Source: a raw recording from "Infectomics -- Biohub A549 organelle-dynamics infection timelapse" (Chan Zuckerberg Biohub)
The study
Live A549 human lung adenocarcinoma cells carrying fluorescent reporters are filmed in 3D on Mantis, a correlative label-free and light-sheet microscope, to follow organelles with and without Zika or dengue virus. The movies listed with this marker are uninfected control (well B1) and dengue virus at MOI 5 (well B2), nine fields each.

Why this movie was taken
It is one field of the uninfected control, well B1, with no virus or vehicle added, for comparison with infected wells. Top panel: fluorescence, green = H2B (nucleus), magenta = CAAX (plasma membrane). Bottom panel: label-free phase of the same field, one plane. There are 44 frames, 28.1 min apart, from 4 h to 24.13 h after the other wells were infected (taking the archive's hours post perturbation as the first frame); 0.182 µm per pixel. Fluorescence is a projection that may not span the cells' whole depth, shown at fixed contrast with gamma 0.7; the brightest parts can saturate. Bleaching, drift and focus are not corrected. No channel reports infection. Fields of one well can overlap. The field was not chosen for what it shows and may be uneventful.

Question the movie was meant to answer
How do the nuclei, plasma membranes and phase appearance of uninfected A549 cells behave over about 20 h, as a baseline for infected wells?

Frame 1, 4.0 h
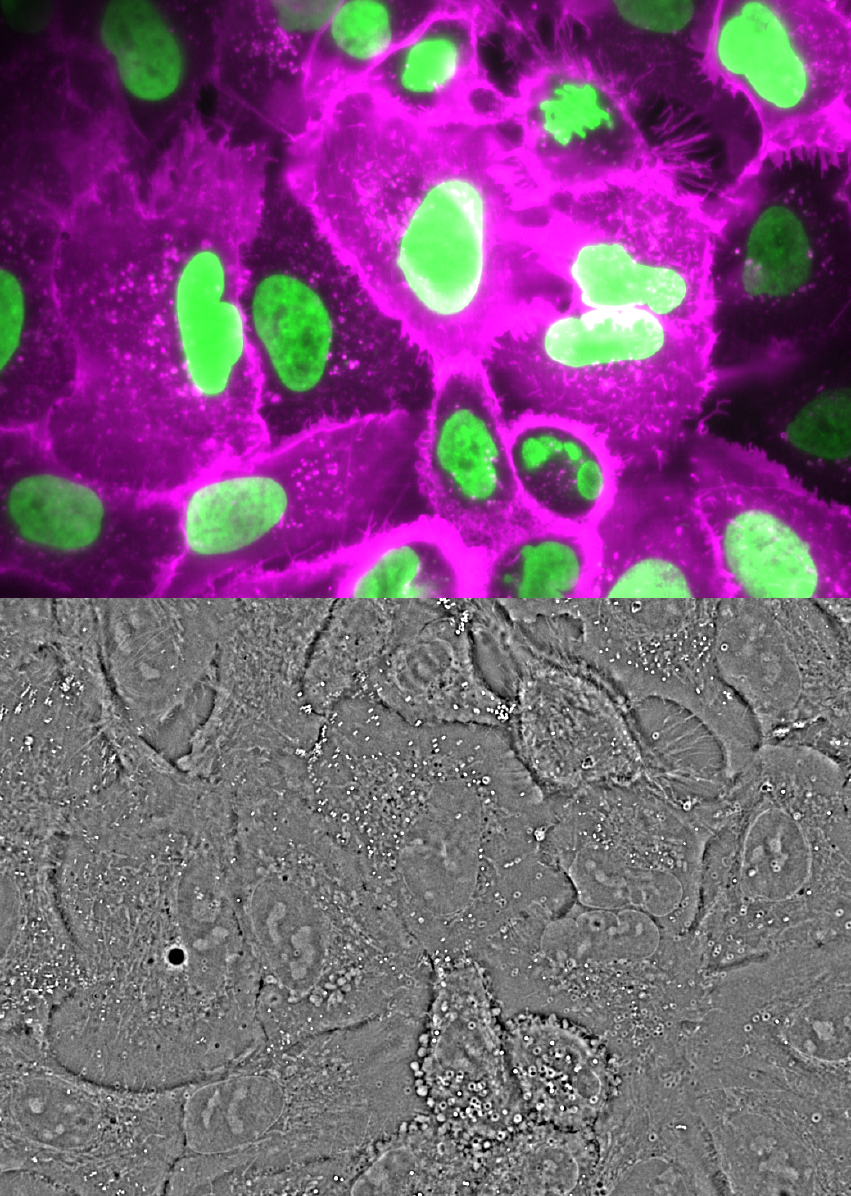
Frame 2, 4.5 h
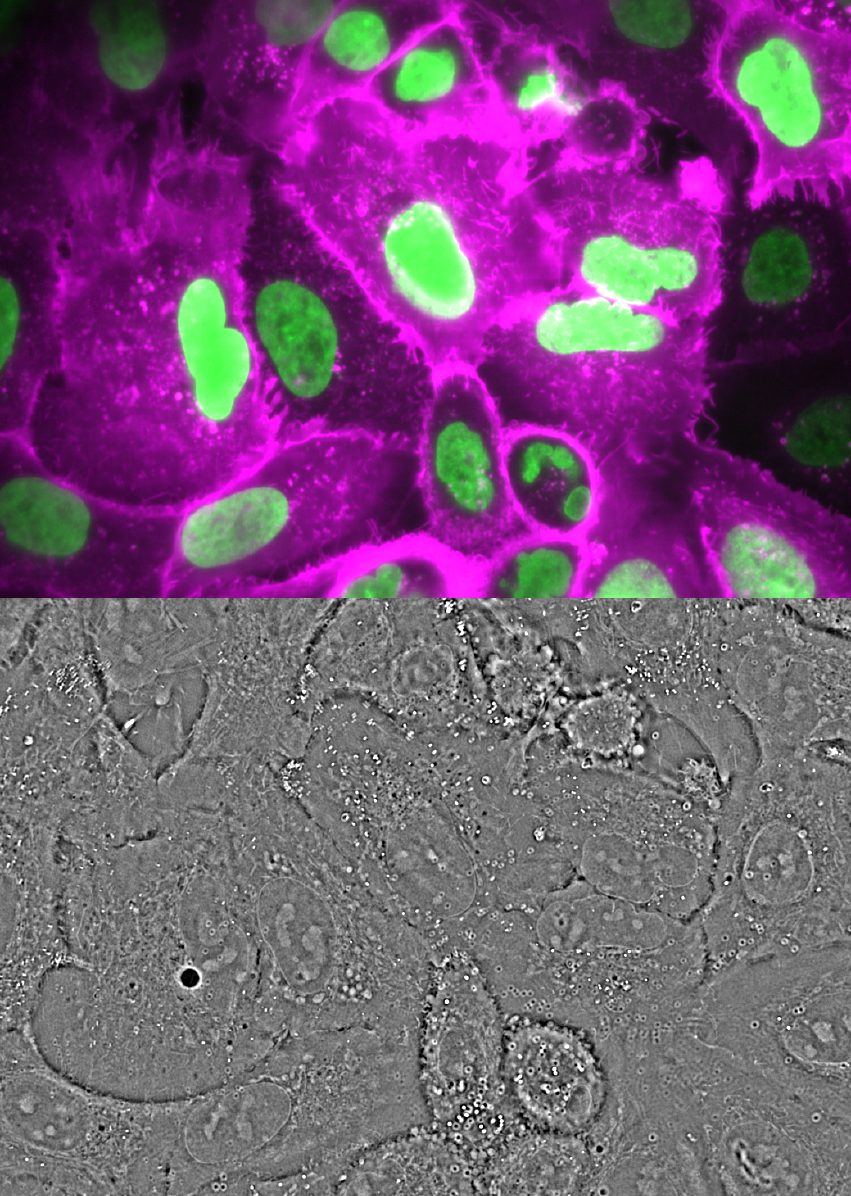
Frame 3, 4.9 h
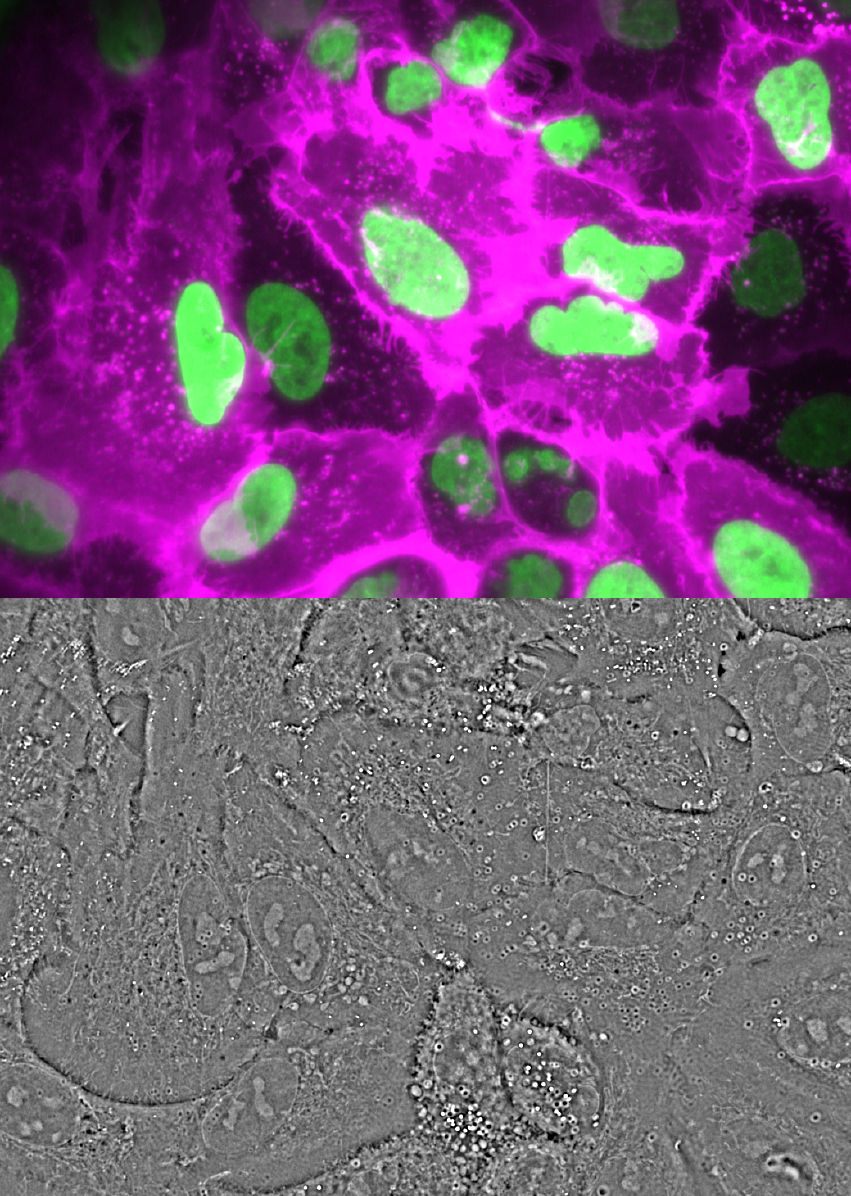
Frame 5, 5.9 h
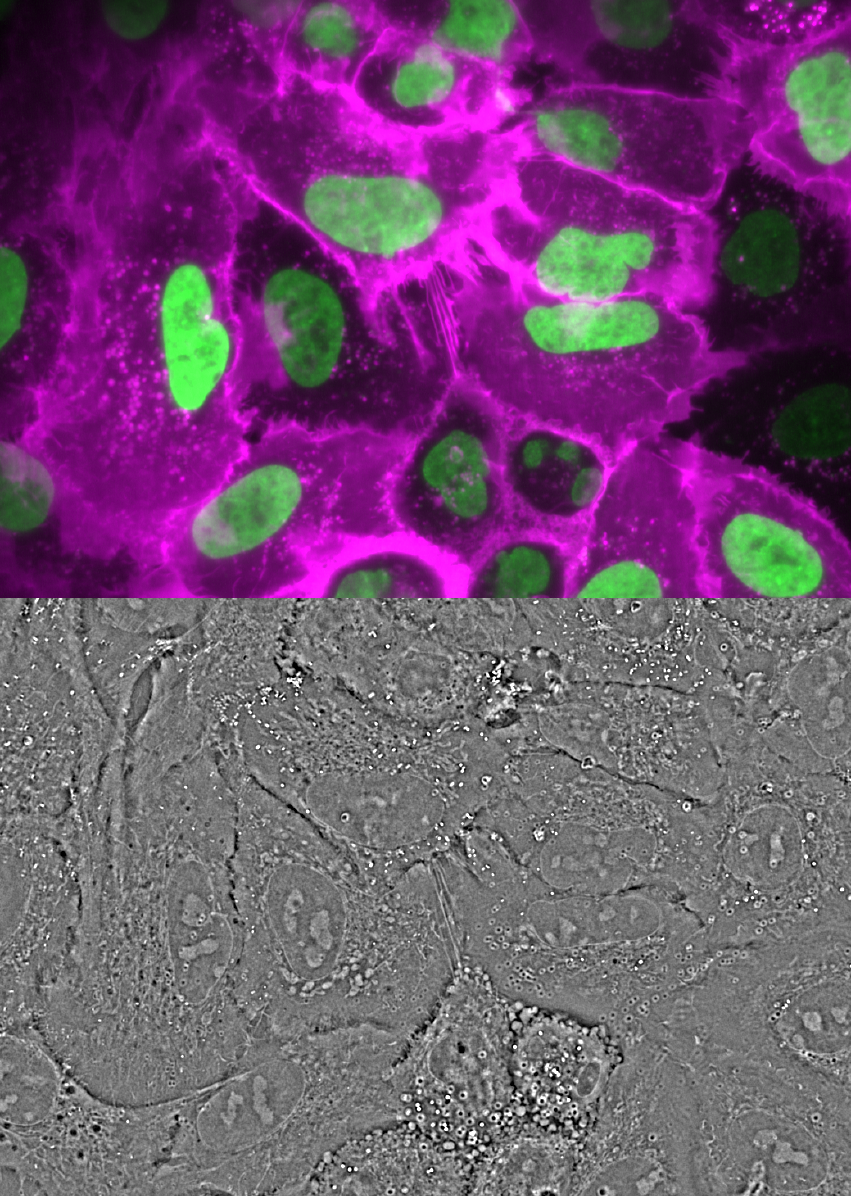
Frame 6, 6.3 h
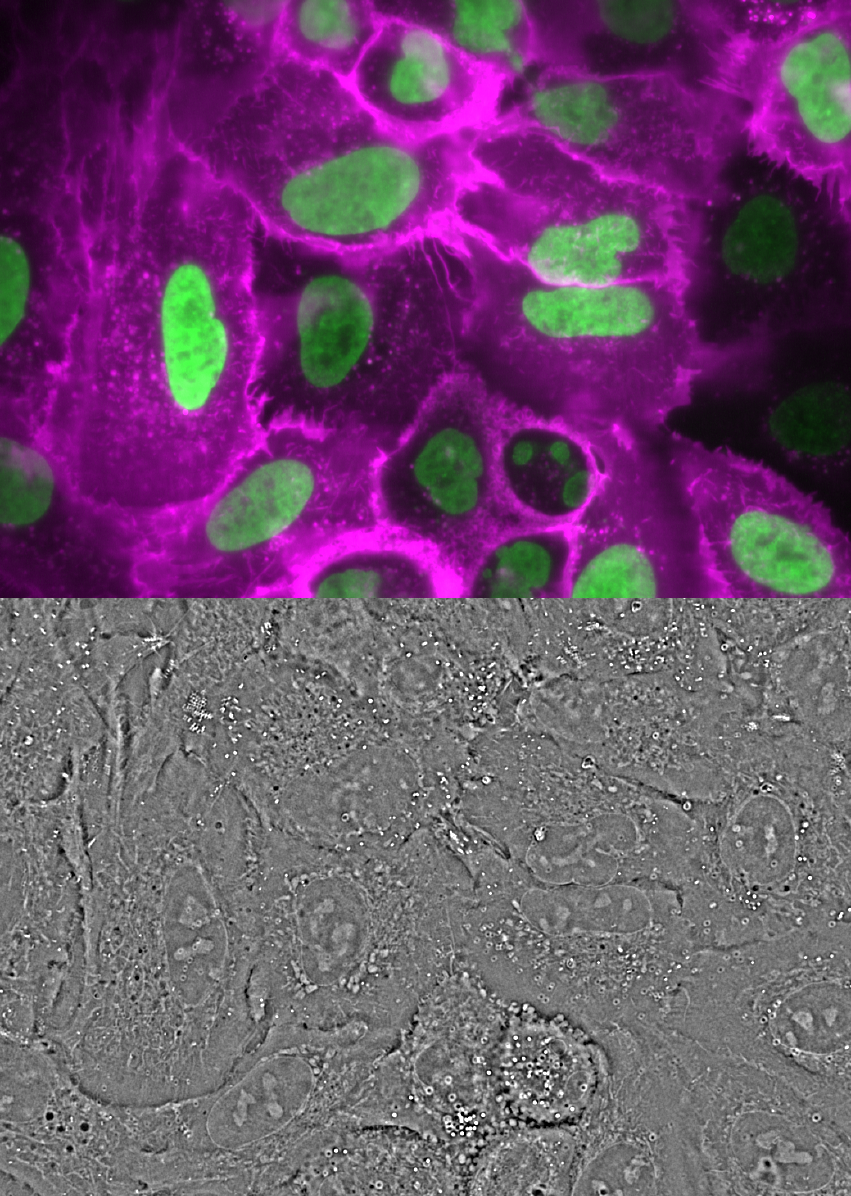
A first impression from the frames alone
The nucleus makes about a half-turn in one consistent direction while the cell detaches and migrates. Seen: the long axis starts upright at 4.0 h, leans with its top away from the apposed pair at 4.5-5.4 h, lies nearly crosswise at 5.9 h, leans the opposite way at 6.3-7.3 h, steepens at 7.7-8.2 h and is upright again by 9.1-10.1 h. Frame-to-frame turns look small enough that direction is not ambiguous. The notes describe these as separate tilts, but in sequence they form one roughly 180 degree rotation in about 5 h, concentrated around the loss of the trailing fibres. Established: nuclei can rotate through dynein pulling, actomyosin flow or unbalanced forces on the nucleus. Inference: one-sided release of rear adhesions may apply a torque, or the whole cell may pivot about its remaining contact. Shape deformation instead of rigid rotation is the main alternative.

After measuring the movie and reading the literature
A nucleus turns half-way round like a wheel
In an uninfected lung cancer cell, the nucleus turned about 180 degrees in one direction over six hours as a solid body while the cell crawled away, and 8 other tracked nuclei out of 67 in six movies also made large solid-body turns, so it is a common event here.

What was not tested comes first. The cause cannot be told from membrane and chromatin labels, nucleoli were not tracked, and how much of the turn is the whole cell pivoting rests on weak or eye-read landmarks.

What is seen is firm. The nucleus of the large cell in the middle of the sheet turns half-way round: its long axis goes through 179 degrees in 5.6 h and 192 degrees in 6.1 h, counter-clockwise apart from one pause, in steps of at most 32 degrees and with little change in elongation. It then only wanders. From frame 3 the chromatin pattern turns with the outline, and a bump on the nuclear edge travels from left to bottom to right; a second texture test agreed at 6 of 6 steps. The first 52 degrees, in saturated frames, rest on outline and bump alone, and one long-span match was indecisive. Neighbouring nuclei turn otherwise, so the stage is not the cause. The projection can hide tilt and depth but could not make texture, bump and outline turn together; sampling every 28 min is fast enough for steps this small. All frames of each track were used.

The first reader was right except that the turn is not concentrated at the loss of the trailing fibres: a third is over before they are drawn out, and the rest is evenly spread.

The granule-rich cytoplasm stays mostly up-left of the nucleus (weak and scattered at frames 5-9), while the rear attachment swings by perhaps 70-90 degrees in the same sense (by eye). So perhaps half the turn is the cell repolarising. Torque from one-sided release of rear adhesions fits a pause and a jump around frames 7-9, but that is one event, and over 1,356 steps turning is only weakly related to speed.

Large turns are common here. In six movies 14 of 68 elongated nuclei turned more than 90 degrees within 6 h by outline, in both directions. Nine of the 14 agreed with texture at every unsaturated step, at least one in each movie, including turns of -246 and +168 degrees in other control fields; four had disagreeing steps and one was mostly saturated. The B1 fields may overlap. The adjacent nucleus rotates the opposite way, which looks gear-like, but neighbours in general show no coupling.

The record has no paper. Rotation of nuclei in moving cells is already known: titles attributing it to dynein are cited in the nearest paper opened, PMC3972233, though they could not be read. What remains is a clean example and a reminder that nuclear orientation is not fixed in the uninfected baseline.

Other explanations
Shape change rather than rotation: excluded from frame 3 on, about 3%.
Stage or image rotation: excluded; in the same frames other nuclei turned -63, -25, -38 and +12 deg, one +97, <1%.
Whole-cell pivot explains everything: the rear swings only about half as far and the granules mostly stay put, but both measures are weak, about 17%.
One-sided release of rear adhesions supplies the torque: 63 deg of turn precede the drawn-out fibres; the pause at frames 7-8 while a strand holds, then a 27 deg step, fits but is one event; across 1,356 steps |turn| correlates weakly with speed (rho 0.18). The needed test, timing of fibre release in many cells, was not done. About 10% as main cause.
Gear-like coupling to the neighbour, which counter-rotates rigidly (texture -66 deg, frames 4-9): step correlation -0.64 in this pair, but neighbours 130-200 px apart average -0.02 +/- 0.06 (26 pairs); 6 of 8 such pairs with large turns were opposite, as were 5 of 6 distant pairs. Probably chance.

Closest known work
Nearest paper opened: PMC3972233 (passages), nuclear oscillation in glioma cells on patterns; a movie legend says that the U87 nucleus does not rotate. Its reference list cites Levy and Holzbaur 2008, 'Dynein drives nuclear rotation during forward progression of motile fibroblasts' (PMC2819424; tried, not in the open collection) and Gerashchenko 2009, 'Dynein is a motor for nuclear rotation while vimentin IFs is a brake'; both known here by title only. Same: nuclear rotation in moving cells. Different: A549 cells in a sheet, a slow half-turn, no motor test. Kumar and colleagues 2014 on actomyosin rotating the nucleus is recalled from memory and was not opened (a remembered id was not available). PMC12582641 and PMC6050267 (abstracts only): keratocyte cell-body and stress-fibre rotation, a different motion. Left as new: only the cell type and a count in this dataset.

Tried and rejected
Against or limiting: of 14 outline turns over 90 deg, 4 had one or two steps where texture disagreed (B_1_001002 at (426,74), B_1_002001 at (549,128), B_2_002001 at (114,322) and (182,195)) and 1 was mostly saturated (B_1_002000 at (644,264)), so outline counts overstate rigid turns. One wider-spaced texture step also failed (B_1_002001, frames 29-32, texture -30 vs outline 64 deg, NCC 0.28), though finer steps of that nucleus agreed 5 of 5. The B_2_002001 match at (708,397) had weak margins at wide spacing (0.62 vs 0.60), but agreed at 7 of 7 finer steps. 
Control for the test: 8 of 8 nuclei with small turns read small by texture. 
Handedness: outline turns over 90 deg were 8 counter-clockwise, 6 clockwise. Neighbour counter-rotation and turn-speed link: see rivals. 
Overlap of B1 fields: no template match above the between-well baseline (0.63-0.93 vs up to 0.94), but smooth ellipses match each other, so the fields are not proven independent. Control versus dengue was not compared: one well each.

